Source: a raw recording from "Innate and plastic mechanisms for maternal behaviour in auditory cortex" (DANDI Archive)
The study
The authors image calcium in neurons of the auditory cortex of female mice during playback of pure tones, recorded pup distress calls, and calls morphed to be faster or slower. They ask how much cortical sensitivity to pup calls is innate, and how experience with pups and oxytocin shape it.

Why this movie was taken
It is one of many recordings comparing females with different experience and different sounds. This virgin female was co-housed with a mother and litter; slowed calls were played then while halorhodopsin inhibited her oxytocin neurons. She was imaged 24 h after her first pup retrieval, during playback of calls with changed intervals between syllables. The inhibition belongs to the earlier co-housing. In vivo two-photon imaging, one grey panel: synapsin-driven GCaMP6f in neurons, brighter as calcium rises with firing. Excerpt of raw frames 630-863 of 1220; 232 frames, about 0.26 s apart, 0 to 59.14 s of clip time. Sound times are not stored, and which morph was playing is unknown. A 3-frame running mean (0.8 s) and 0.6 px smoothing blur brief events; contrast is fixed, gamma 0.7. No motion or bleaching correction; scale unknown; view may be rotated or mirrored. Not chosen for its content, so it may be uneventful.

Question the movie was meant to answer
Do auditory cortex neurons change in brightness during playback of tempo-morphed pup calls, and if so which cells, when and how strongly?

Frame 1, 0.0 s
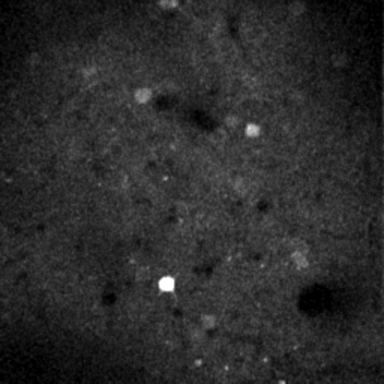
This is a patch of living auditory cortex, probably upper layers, where neurons receive sound-driven input from thalamus and from each other. When a neuron spikes, voltage-gated channels admit calcium, which binds GCaMP6f and brightens the soma; pumps and buffers then clear it over roughly a second, so brief bursts should appear as fast rises with slower decays. Excitatory cells here typically fire sparsely because local interneurons restrain them. The experiment asks whether any of these cells follow pup calls whose syllable timing has been altered, a day after this virgin first retrieved pups.

At this moment the network looks mostly quiet. The tissue carries a dim, even glow from the neuropil, the mesh of labelled dendrites and axons, and most somata barely rise above it. A few cell bodies stand out, and one is saturated, with thin processes leaving it. A single frame cannot separate sustained firing from high indicator expression; cells bright right across the nucleus may be overloaded with GCaMP and respond poorly, and saturation would hide further rises in the brightest. Small bright points are probably dendrites or boutons in cross-section. The dark round and elongated gaps are probably blood vessels or their shadows, and the smaller ones may be unlabelled cells.

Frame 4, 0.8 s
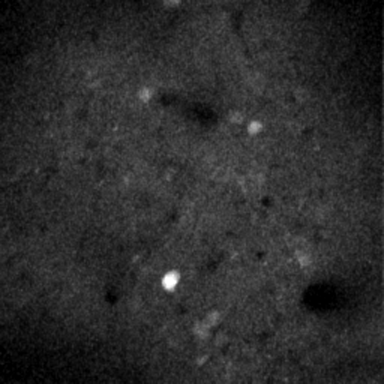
The brain is moving under the microscope here, and no neuron shows a convincing calcium response. From about 0.5 s the somata and the dark vessel-like gaps all shift the same way by a fraction of a cell width, which separate cells changing their firing could not produce. The most likely cause is a body movement, such as a postural shift, pressing or sliding the cortex against the cranial window.

The tissue probably also moved in depth. The fine bright points fade, as expected if thin dendrites or boutons have left the thin optical section, and the brightest neuron loses its visible processes and some of its saturated area. Below it, a faint soma becomes a pair of pale bodies, more likely neighbours entering focus than cells starting to fire. The slight dimming of other somata is equally ambiguous: it could be calcium clearing, but a different slice through each cell explains it as well. Any sound response hidden within this movement cannot be recovered.

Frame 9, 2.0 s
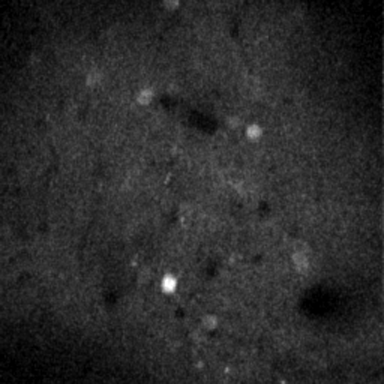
The cortex is still displaced, and that movement explains most of the brightness changes better than neuronal firing does. Somata and vessel-like gaps keep travelling until about 1.0 s, stay displaced until 1.5 s, then swing back the opposite way, slightly past where they began, by 2.0 s. This suggests the animal is settling after a postural change, or that the tissue is rebounding.

Cells change in opposite directions during this shift, as expected if the optical section is cutting them at new depths. The brightest neuron narrows, the soma beside the elongated gap dims while the tissue is displaced and becomes fuller as it returns, and a faint soma farther out emerges. The pale pair below the brightest neuron separates into two distinct bodies, supporting the idea of neighbouring cells. One of them is clearest near 1.0–1.5 s and has nearly faded by 2.0 s. That time course could fit a small calcium transient, but it rises and fades with the displacement, so passage through focus is likelier. No sound response can be identified.

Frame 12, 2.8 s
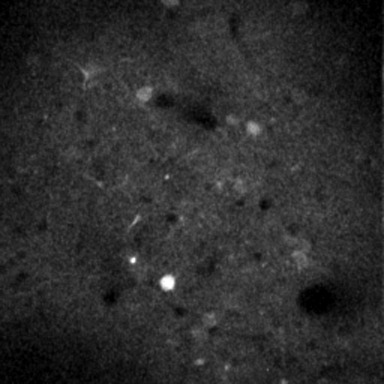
Calcium now probably enters several fine processes and one outlying cell, just as the tissue comes back to rest. By 2.3–2.6 s the cortex has returned to within a small fraction of a cell width of its starting position, and the background of gaps and points matches the first frame again. Yet structures that were faint in that frame are now bright. The outlying cell sharpens by 2.8 s from a diffuse patch into a tapering soma with thin branches, a short oblique process lights up between it and the brightest neuron, and a small point beside the brightest neuron climbs to near saturation.

Because the same depth showed little at these places before, calcium influx fits better than a new optical section, although a slight leftover depth offset remains possible. Spikes in the outlying cell could be invading its dendrites; the point may be a dendrite or bouton of a cell outside the section. The brightest neuron becomes rounder and the soma beyond the far end of the elongated gap softens, which refocusing could explain. Whether a sound or the movement triggered this activity is unknown.

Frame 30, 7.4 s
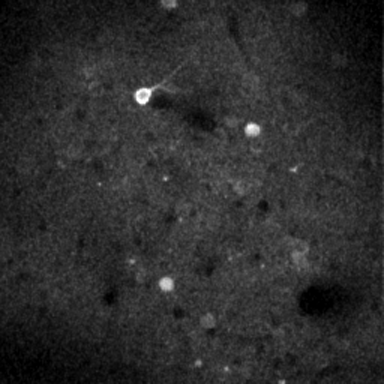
Three cell bodies now give clear calcium transients in sequence, while their neighbours and the vessel-like gaps hold nearly still. The soma beyond the far end of the elongated gap brightens slightly by 5.1 s and saturates by 5.6 s with long thin branches lit on several sides, probably by spikes invading its dendrites; the branches fade by 6.1 s, well before the soma. A soma cut by the edge of the view roughly doubles in brightness between 5.1 and 6.1 s, so the two may share input or simply coincide. The soma at the gap's other end stays dim through 6.7 s, then flares by 7.4 s along with its dendrites. Its darker centre is the nucleus, from which GCaMP is largely excluded, a sign of healthy expression.

A short process elsewhere brightens by 6.7 s, possibly a separate dendritic event. The tapering outlying cell, the originally brightest neuron and the point beside it fade gradually while the tissue is steady, as expected when calcium is cleared. The staggered, sparse firing could be sound-driven or spontaneous; without sound times, neither can be chosen.

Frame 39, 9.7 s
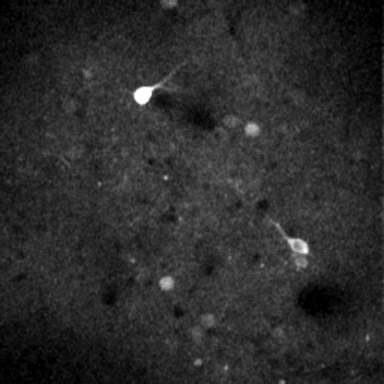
The neuron beside the elongated gap fires again before its first calcium load has cleared, and two adjoining cells near the large dark gap then fire one after the other. The first neuron is still a bright ring at 8.2 s. By 8.7 s its soma is saturated right across the nucleus, probably from a stronger burst adding to residual calcium. The nucleus is most likely masked by glare from cytoplasm above and below it. The soma stays saturated to 9.7 s, so continued firing and slow clearance look the same.

Near the large dark gap, one cell of the close pair brightens from 7.9 s, most strongly on one side, peaks at 8.4 s and is already dimming when its partner, previously dim, lights up between 9.2 and 9.7 s with one dendrite. About a second separates them, so touching cells are recruited independently or in sequence. Gaps hold still, so calcium influx is much likelier than refocusing. The soma beyond the elongated gap keeps dimming, and the short process fades by 8.2 s, supporting a brief dendritic event. Any link to sound is unknown.

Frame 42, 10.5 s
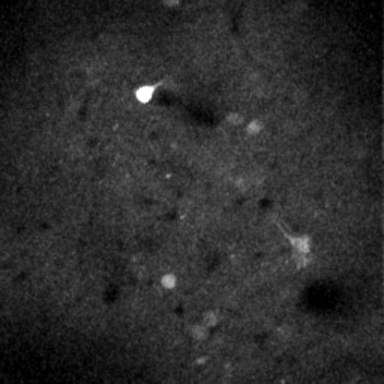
The cortex moves again, probably with another postural change by the animal, and this interrupts the view of the two active neurons. From 10.0 s, somata and vessel-like gaps shift together by a fraction of a cell width. Fine bright points vanish in separate places, and new small dark gaps appear, so the section has also changed depth.

The recently activated neuron near the large dark gap loses its ring and clear nucleus by 10.2 s, becoming a dimmer, lumpy patch. The section now probably grazes cytoplasm and dendrite bases above or below the nucleus; its doubled dendrite may be two positions averaged together. Some calcium may be clearing too, but the two effects cannot be separated. The neuron beside the elongated gap stays saturated while its long dendrite shrinks to a stub, which suggests the dendrite left focus, not that its calcium collapsed. No new transient is convincing.

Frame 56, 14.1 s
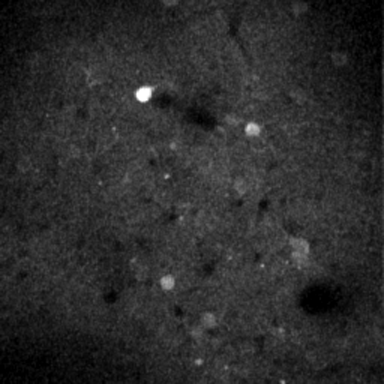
The neuron near the large dark gap is now clearing its calcium, while the neuron beside the elongated gap still holds its own. The first keeps a bright soma and dendrite at 11.0 s, but both dim by 11.8 s and the soma then fades slowly, ending about as dim as its close neighbour. The tissue has largely settled by then, so pumps and buffers removing calcium after spiking stopped is the likelier cause, although some depth change remains possible.

The neuron beside the elongated gap stays saturated more than five seconds after its second flare. GCaMP6f usually decays faster than this after a brief burst, so continued spiking is probable, with a large calcium load or slow clearance as alternatives. Its bright area shrinks slightly, perhaps the start of decline.

By 14.1 s the soma beyond that gap brightens moderately. This may be a new small transient, but its neighbour dims and faint distant somata emerge together, so refocusing could contribute. No synchronized population response appears.

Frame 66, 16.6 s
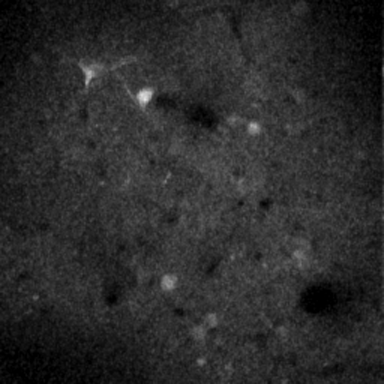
The tapering outlying neuron now fires strongly, and calcium rises through its dendrites as well as its cell body. This cell, on the opposite side of the bright neuron from the elongated gap, is a faint patch at 15.4 s. By 15.9 s its tapering soma and several branches are lit, as expected if spikes spread back into the dendrites and open calcium channels there. A long, thin process running past the bright neuron toward the central neuropil lights up along much of its length at the same time. It could be a dendrite of the newly active cell or belong to another neuron, since no junction is clear. Gaps and most fine points hold still until about 15.9 s, so calcium entry fits better than refocusing.

Beside the soma beyond the elongated gap, a small point flares from 14.3 to 16.0 s, possibly a dendrite or bouton filling with calcium. The bright neuron gradually loses saturation from 14.6 s, consistent with calcium finally clearing. From 16.1 to 16.6 s somata and gaps shift and fine points vanish or elongate, so the tissue has moved again; the long process's partial loss and further soma dimming are therefore ambiguous.

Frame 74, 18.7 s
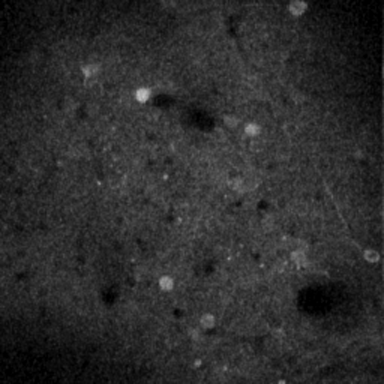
Two more neurons now become active, roughly half a second apart, at two different edges of the view. The first, beyond the thin dark vessel-like line, is barely visible at 17.7 s, rises by 17.9 s and is a clear ring by 18.4 s. The second, beyond the large dark gap, begins at 18.4 s and brightens by 18.7 s together with a long, thin process pointing toward it, probably its dendrite invaded by spikes. Both keep dark nuclei, as in healthy GCaMP-expressing cells. Tissue drift is now small and slow, so calcium entry is likelier than refocusing. Their near-coincidence could reflect shared input, sound-driven or not, or chance.

The tapering neuron is shutting down: its branch fades by 17.7 s and its soma dims steadily, probably as calcium clears. The long process beside the bright neuron vanishes abruptly by 16.9 s, during movement, so it more likely left focus. The pale pair changes too, one becoming a ring as the other fades, which also suggests slight refocusing.

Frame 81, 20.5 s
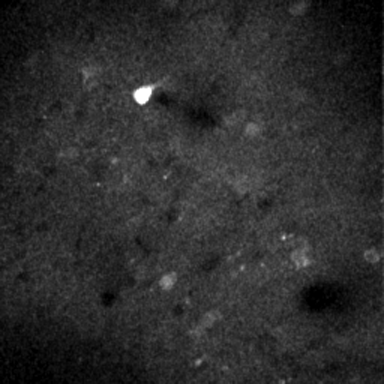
The neuron beside the elongated gap fires a third time, just after the two edge cells. Calcium rises from 18.9 s: by 19.2 s its cytoplasm is a bright ring around a darker nucleus, and by 19.5 s the soma is saturated and its dendrite lit. It stays saturated to 20.5 s, so its peak is hidden.

Near the large dark gap, the cell that fired at 8.4 s fires again, rising from 18.7 s to about the same peak at 19.5 s, while its partner stays dim. A small point beside it flares by 18.9 s and saturates, and a broken line of processes runs from there into the central neuropil, lit at 19.2–19.5 s and mostly gone by 20.0 s. The pieces may be one dendrite of that cell weaving through the thin optical section, though no continuous link is visible. With the gaps still steady, calcium entry fits best. Four cells active within about a second could reflect shared input, from sound or a change in arousal, or chance.

Both edge cells dim by 20.0 s, probably clearing calcium after short bursts. At 20.5 s gaps blur and points double, so the tissue is moving and the point's late fading is ambiguous.

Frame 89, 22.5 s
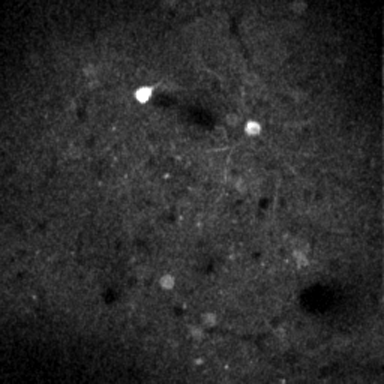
The neuron beyond the far end of the elongated gap fires again, about three seconds after the neuron beside that gap flared. Its soma is pale through 22.0 s, brightens by 22.3 s and is nearly saturated by 22.5 s around a darker nucleus, so calcium is still rising. Thin, partly curved processes light up around it at the same time, mostly on one side. They match the branches that lit with its first transient, so they are probably its own, invaded by spikes, although some could belong to other cells. The gaps are nearly still from 22.0 s, so calcium influx explains the rise better than refocusing.

Before that, the tissue moved in depth. By 21.2 s a pale neighbouring soma and the thin vessel-like line emerge, while the points near the large dark gap fade. The edge cell beyond that gap, which had brightened slightly again around 20.2–20.7 s, fades smoothly to background between 21.0 and 22.5 s, partly after the tissue has settled, so calcium clearance is the better reading. The neuron beside the elongated gap stays largely saturated, hiding any further spiking.

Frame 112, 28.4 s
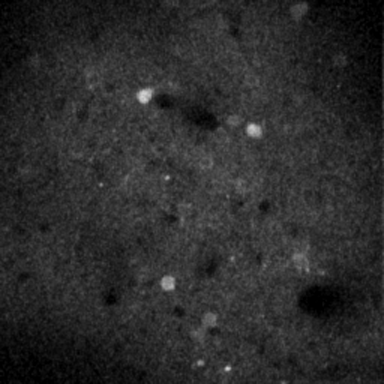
The network becomes quieter: the two neurons at either end of the elongated gap clear calcium, and only weaker events follow. The neuron beyond the gap is brightest at 22.5–23.3 s, then declines to a moderate, even glow by 28.4 s, consistent with pumps and buffers removing calcium. The thin processes around it are already gone by 23.6 s. Thin dendrites usually clear calcium faster than somata, having more membrane per volume, but slight defocus could also hide them, since this soma's nucleus fills in at the same time. The short process that lit at 6.7 s brightens again at 22.8–23.3 s, a repeat that favours a real calcium event, although the tissue moves as it peaks.

The neuron beside the gap slowly loses its saturated area, which is gone by 26.6 s. After some seven seconds, continued spiking followed by silence is more plausible than a single burst. Both somata swell slightly together at 25.1–25.9 s, which could be renewed firing or refocusing.

The edge cell beyond the thin vessel-like line brightens by nearly half between 25.9 and 27.4 s, then fades within half a second. The background barely changes, so a small calcium transient is likely.

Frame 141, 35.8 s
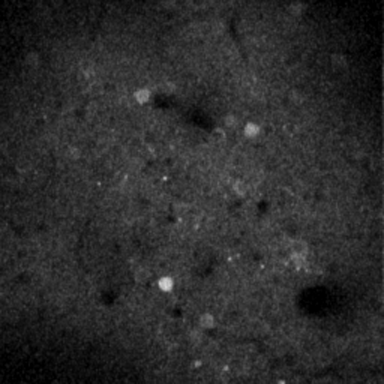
Several neurons fire one after another here, ending with a strong burst in the neuron just above the pale pair, apparently the one that was saturated at the start. A dim soma near the edge of the view first doubles in brightness at 28.4–29.2 s and fades over several seconds. Then, at 31.2–31.7 s, a soma on the tapering neuron's side of the view nearly doubles and returns most of the way within a second, a decay fast enough for a brief burst, while the tapering neuron and its branches brighten weakly beside it. The background and gaps stay steady, so calcium entry fits all three better than refocusing.

The neuron above the pale pair, which has been flat, shows a bright ring around a darker nucleus by 32.3 s and is saturated by 32.8 s. Short processes at its base and a spray of long branches toward the central neuropil light up at 32.5–33.3 s, then fade while the soma is still bright; the soma is dimming from 33.3 s. Spikes travelling back into its dendrites would explain this. The neuron beside the elongated gap keeps clearing and does not fire again. Shared sound input, or chance, could produce this sequence.

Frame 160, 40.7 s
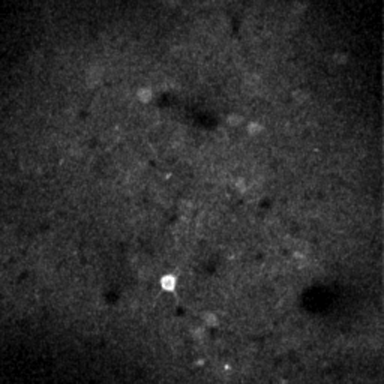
The neuron above the pale pair fires again, about seven seconds after its last burst, just as the cortex moves. Until then it was clearing calcium: its soma dims from 35.8 s to a smooth, moderate glow by 39.9 s, without a new rise, slower than GCaMP6f usually decays after a brief burst. By 40.7 s its cytoplasm is a saturated ring around a less bright nucleus, and thin dendrites appear on several sides, probably invaded by back-propagating spikes.

Over the same interval the gaps shift together, fine points near the large dark gap fade, and the somata at the elongated gap become dimmer or patchier. Refocusing may therefore help reveal the ring and dendrites, but a soma this much brighter, while its neighbours are not, is best explained by calcium influx. The repeat could reflect sound preference, or a burst tied to movement or arousal; without sound times, these cannot be separated.

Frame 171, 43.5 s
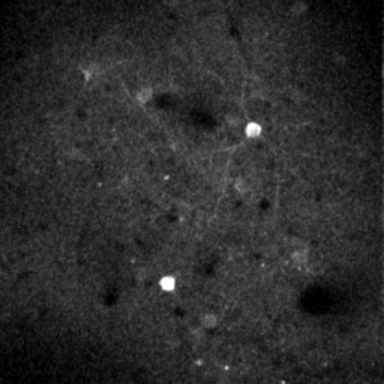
Three neurons fire in sequence within about three seconds, the first two sending calcium far into their dendrites. The neuron above the pale pair completes its burst: by 41.2 s its soma is saturated and a spray of branches lights up toward the central neuropil. Those branches mostly fade by 42.0 s while the soma stays saturated. The gaps are nearly still by then, so this favours faster calcium clearance from thin dendrites over loss of focus.

The neuron beyond the far end of the elongated gap then rises between 42.5 and 43.0 s and saturates by 43.5 s. Long branches brighten with it, one leading back to the soma, supporting the earlier view that such processes are its own, invaded by spikes.

By 43.5 s the third neuron's tapering soma and branches also light up. The long process past the neuron beside the gap returns with it, making it more likely that cell's dendrite. That neighbour stays dim, so recruitment is selective; shared input or chance could explain the sequence.

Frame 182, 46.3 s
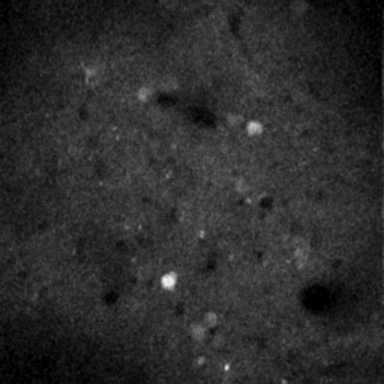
Calcium is leaving the two bright neurons, while a separate, brief event lights fine processes with no bright soma to account for it. The neuron beyond the far end of the elongated gap loses most of its long branches by 44.0 s and the last stub soon after, yet its soma dims gradually to 46.3 s. The tissue is steady at first, so this again supports faster clearance from thin dendrites. The neuron above the pale pair also dims, losing its last saturated area by about 44.5 s. The tapering neuron peaks at 43.8 s and its branches fade more slowly, with a slight second rise of its soma at 45.1–45.6 s.

At 45.1 s a short process beside a small dark gap and a thin strand ending in bright points appear in the central neuropil, strengthening by 45.3–45.8 s, along with a few isolated points. The larger gaps barely move at onset, so calcium entry is likely. The tapering neuron's small rise is simultaneous, but nothing connects it to these processes. The strand and points could be an axon with boutons, or dendrites of cells outside the section. By 45.8 s points double, and by 46.3 s somata and gaps have shifted, so their fading is ambiguous.

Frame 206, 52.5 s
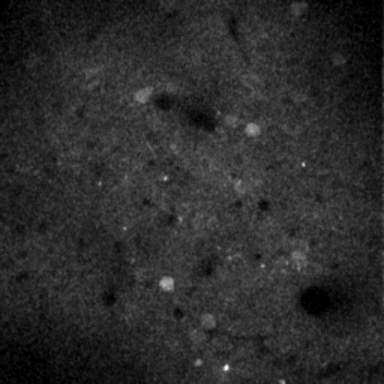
The network is mostly quiet: the neurons that fired in sequence clear their calcium, and only weak events appear. The neuron above the pale pair, already below saturation, dims to a moderate, even glow, about eleven seconds after its burst. The soma beyond the far end of the elongated gap fades more gently. Such slow decay, without a large new rise, suggests lingering low-rate spiking or slow clearance in cells with heavy calcium buffering by GCaMP; their filled nuclei fit the latter, but a section grazing the cytoplasm could look similar. The tapering neuron's remaining branches dissolve into neuropil by 48.4 s.

The edge cell beyond the thin vessel-like line brightens by more than half between 46.3 and 47.1 s and rises again near 49 s before fading. Its first rise overlaps the tissue's return from displacement, but it outlasts that by seconds, so some calcium entry is likely. At 50.9–51.7 s, with the tissue steady, a dim soma near another edge and the pale soma at the far end of the elongated gap brighten slightly, probably small transients. One isolated point, lit also around 45.6 s, brightens from 51.5 to 52.5 s, most likely calcium in a bouton or dendrite. Fine points that soften around 48.4–49.4 s reflect small movements.

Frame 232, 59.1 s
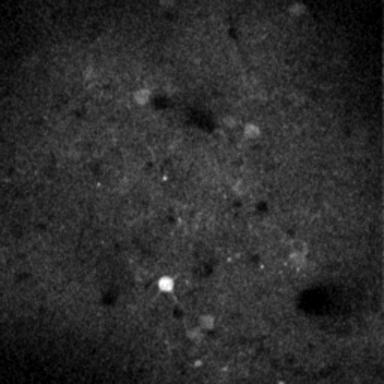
The neuron above the pale pair fires its third clear burst of the excerpt, after two weaker responses elsewhere. First, the edge cell beyond the thin vessel-like line nearly doubles in brightness between 53.0 and 53.8 s, its strongest transient so far, and decays over the next two seconds; the tissue is steady at onset, so calcium entry is the best reading. A point near the pale pair appears around 54.8 s during a brief displacement, as points there did at 21 s, so it may only have entered focus. By 56.8 s the fainter of the pair brightens modestly and fine branches light up around both cells while the gaps nearly hold, suggesting that this cell, too, can fire, though the branches' owner is unclear.

Between 57.3 and 58.1 s the upper neuron's soma saturates and its dendrites fill, including long branches into the central neuropil, as at 41.2 s, probably through back-propagating spikes. By 59.1 s only proximal stubs remain and the soma starts to dim. The tissue shifts only slowly, again favouring faster dendritic clearance. Its repeated bursts, roughly 8 and 17 s apart, could be sound-driven, but sound times are needed to test that.

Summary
Auditory cortex neurons turn spikes into calcium entry, which GCaMP6f reports, and inhibition and selective input usually keep their firing sparse. Here about ten of the visible neurons brighten clearly, with a few weaker ones, in staggered bursts over steady neuropil. The neuron above the pale pair starts saturated and fades. The tapering cell probably fires near 3 s. The neuron beyond the elongated gap and a cut edge soma fire at 5–6 s, the neuron beside that gap at 7.4–8.7 s, and two adjoining cells near the large dark gap at 8.4 and 9.5 s. The tapering neuron fires at 15.9 s. Two edge cells, the neuron beside the elongated gap and one cell near the large gap fire at 17.9–19.5 s, and the cell beyond the elongated gap at 22.5 s. A soma on the tapering neuron's side fires at 31.5 s. The neuron above the pale pair bursts at 32–33 s, at 40.7–41.2 s, when two others follow by 43.5 s, and at 57.3–58.1 s; an edge cell fires at 53.8 s. Dendrites often light up with their somata but clear faster. Brain movement hides or mimics changes near 0.5–2.0, 10.0–10.5, 16.1–16.6, 20.5–21.2, 40.2–40.7 and 45.8–46.3 s.

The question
Partly. Some neurons clearly brighten during the recording. The firm examples are the neuron beside the elongated gap (7.4–9.7 and 19.2–19.5 s), its counterpart beyond the gap (5.6, 22.5, 43.5 s), the two cells near the large dark gap (9.7 s; 8.4 and 19.5 s), the tapering cell (15.9, 43.5 s), the edge cells (18.4–18.7 s, and one again at 53.8 s), the cut edge soma (6.1 s), the soma on the tapering cell's side (31.5 s) and the neuron above the pale pair (33, 41, 58 s). Responses range from modest to saturated, so peak strength is unmeasurable in the strongest. The movie cannot show that pup calls caused any of them, or reveal tempo preference, because sound times and morph identity are missing. The neurons at the two ends of the elongated gap and the one above the pale pair also fire in two other recordings of this mouse, one with prototypical calls, so their activity is not exclusive to this set of sounds. The movie also cannot show what the earlier oxytocin-neuron inhibition did, without comparison animals.

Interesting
1. Cytoplasm brightens before the nucleus, by roughly a quarter to half a second, and somata then fade as smooth, filled discs for many seconds (ring at 7.2 and 40.7 s, filled about half a second to a second later). Calcium may reach nuclear GCaMP late and linger there; nuclear calcium can drive gene expression linked to plasticity. In cultured hippocampal neurons the nuclear envelope itself does not measurably delay calcium [PMC1950097], so diffusion or indicator properties would have to explain the lag. Confidence is low, since glare, saturation, overexpression, focus or the 0.8 s averaging could contribute. Separate nuclear and cytoplasmic indicators, imaged fast and unsaturated, would test it.

2. Some bursts last many seconds, above all in the neuron beside the elongated gap (saturated 8.7–14.8 s). In trained mice, about 5% of upper-layer auditory cortex neurons answer a learned sound with prolonged high-rate bursts that are largely absent in untrained mice [PMC7459331]; a pup-experienced virgin might have similar cells. Confidence is low without sound times or spikes. The apparent clusters at 17.9–19.5 and 41–43.5 s are weaker evidence for shared input: about 12 pairs of onsets fall within 1 s of each other, against 11 expected if each cell's events were shifted at random, and onsets do not follow tissue movement more than chance. Sound logs, body video and targeted electrical recording would test it.

3. Fine processes light up without an identifiable active soma (6.7 s, and the same process at 23 s; 45.1–45.8 s). Calcium in axonal boutons accompanies spiking, while dendritic rises can reflect synaptic input or local regenerative events [PMC6664352], so these could be axons or local dendritic spikes of cells outside the section. Confidence is moderate that calcium rose, low on the source. Sparse labelling with depth stacks and fast multi-plane imaging would trace the owner.

